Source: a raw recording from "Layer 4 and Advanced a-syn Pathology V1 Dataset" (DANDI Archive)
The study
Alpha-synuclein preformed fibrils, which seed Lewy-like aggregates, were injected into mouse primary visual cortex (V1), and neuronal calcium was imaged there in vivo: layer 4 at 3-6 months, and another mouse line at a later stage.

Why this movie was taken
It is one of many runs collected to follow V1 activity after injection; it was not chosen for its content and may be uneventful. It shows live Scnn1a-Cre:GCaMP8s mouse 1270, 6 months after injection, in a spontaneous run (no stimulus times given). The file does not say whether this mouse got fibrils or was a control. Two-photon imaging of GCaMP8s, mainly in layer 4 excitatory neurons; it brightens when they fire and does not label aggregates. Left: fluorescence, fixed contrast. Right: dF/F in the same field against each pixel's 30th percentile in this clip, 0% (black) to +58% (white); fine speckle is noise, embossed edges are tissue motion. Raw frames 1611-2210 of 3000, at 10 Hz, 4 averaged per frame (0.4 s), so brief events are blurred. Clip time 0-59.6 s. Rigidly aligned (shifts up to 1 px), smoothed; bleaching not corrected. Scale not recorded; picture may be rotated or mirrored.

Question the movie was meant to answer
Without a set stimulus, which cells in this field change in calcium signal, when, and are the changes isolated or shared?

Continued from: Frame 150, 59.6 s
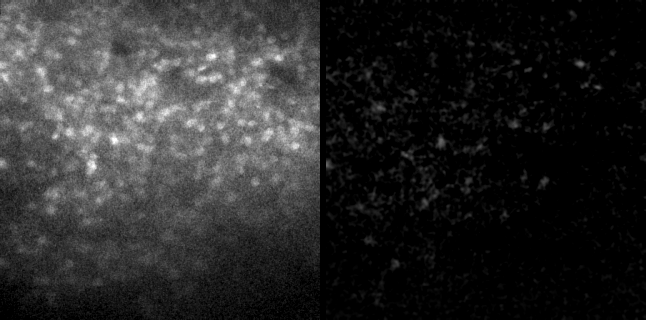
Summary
Layer 4 excitatory neurons normally combine thalamic and recurrent input. When they spike, calcium enters and GCaMP8s brightens, then fades as calcium is cleared. In this spontaneous run, small, changing groups of cells were active while most neighbours stayed near baseline. About half a dozen somata were clearly raised at 0.0 s. Staggered bursts led to a broad, partly shared episode with crests at 2.4 and 4.0-4.4 s, then small clusters near 10 s and 18.8 s. The widest recruitment, nearly thirty somata, came at 24.8-25.2 s and left two dominant cells at 26.0 s. Several rose around 28 s. Distant cells became co-active at 31.2-32.0 s; one was still maximal at 34.4 s. One soma stood out at 39.6 s, upper-cluster cells were active in overlapping succession from 40 to 48.8 s, and short bursts led to near quiet by 59.6 s. Individual rises were often abrupt and their falls slower, fitting spike bursts that taper off. Field-wide signals of roughly 5-15% came and went, probably mostly neuropil calcium driven by shared input.

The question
The movie answers this in large part. Isolated changes are clear: two strong somata persist against a dark background at 26.0 s, and one dominates at 39.6 s. Small-group sharing is also supported, as at 10.0, 18.8 and 31.2-32.0 s, although members often peak or fade at different times. Broader sharing is supported at 2.4-4.4 and 24.4-25.2 s, when two dozen or more somata rise with the neuropil. The diffuse signal itself is probably real: it lifts every part of the field, does not follow sideways shifts, differs in shape between events, and leaves the pattern of cells intact, whereas a focus change should dim some cells while brightening others. A small axial or instrumental contribution cannot be excluded without a structural marker, and modest somatic rises partly include neuropil light. The averaging blurs onset order. Because treatment is unknown and aggregates are unlabelled, no synuclein effect can be inferred.

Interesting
1. Close neighbours sometimes peak in succession, as in the upper cluster (43.2-48.8 s), but alternation is not a rule. Across the clip, near pairs are no more negatively correlated than distant ones once the shared signal is removed, and the pair beside the probable vessel is positively correlated. Overlapping input with separate spike timing is a sufficient explanation. Confidence is moderate for this one-minute clip. Test it in longer traces, then with paired recordings.

2. Some somata stay active for seconds: two different upper-cluster cells are maximal in turn, one from 40.0 to 41.6 s and the next from 43.2 to 46.4 s. GCaMP8s in mouse V1 has a median half-decay near 0.14 s after visual stimulation (PMC10060165), so repeated spiking is likely; slow calcium clearance is possible. I am fairly sure of the duration, not the cause. Combine imaging with cell-attached recording, and compare fibril and control mice with aggregate staining.

3. Diffuse signal can build over about a second (26.8-28.0 s) and fade slowly (33.2-34.4 s) or collapse within 0.4 s (20.4-20.8 s). The fast form is still within the sensor's decay, so both could be neuropil activity, which in mouse V1 layer 2/3 is coherent over at least 200 micrometres (PMC5519560). Whether arousal drives it is unknown. Confidence is moderate that it is mostly neural, low for arousal. Record pupil and running with a calcium-insensitive structural marker and axial motion tracking.

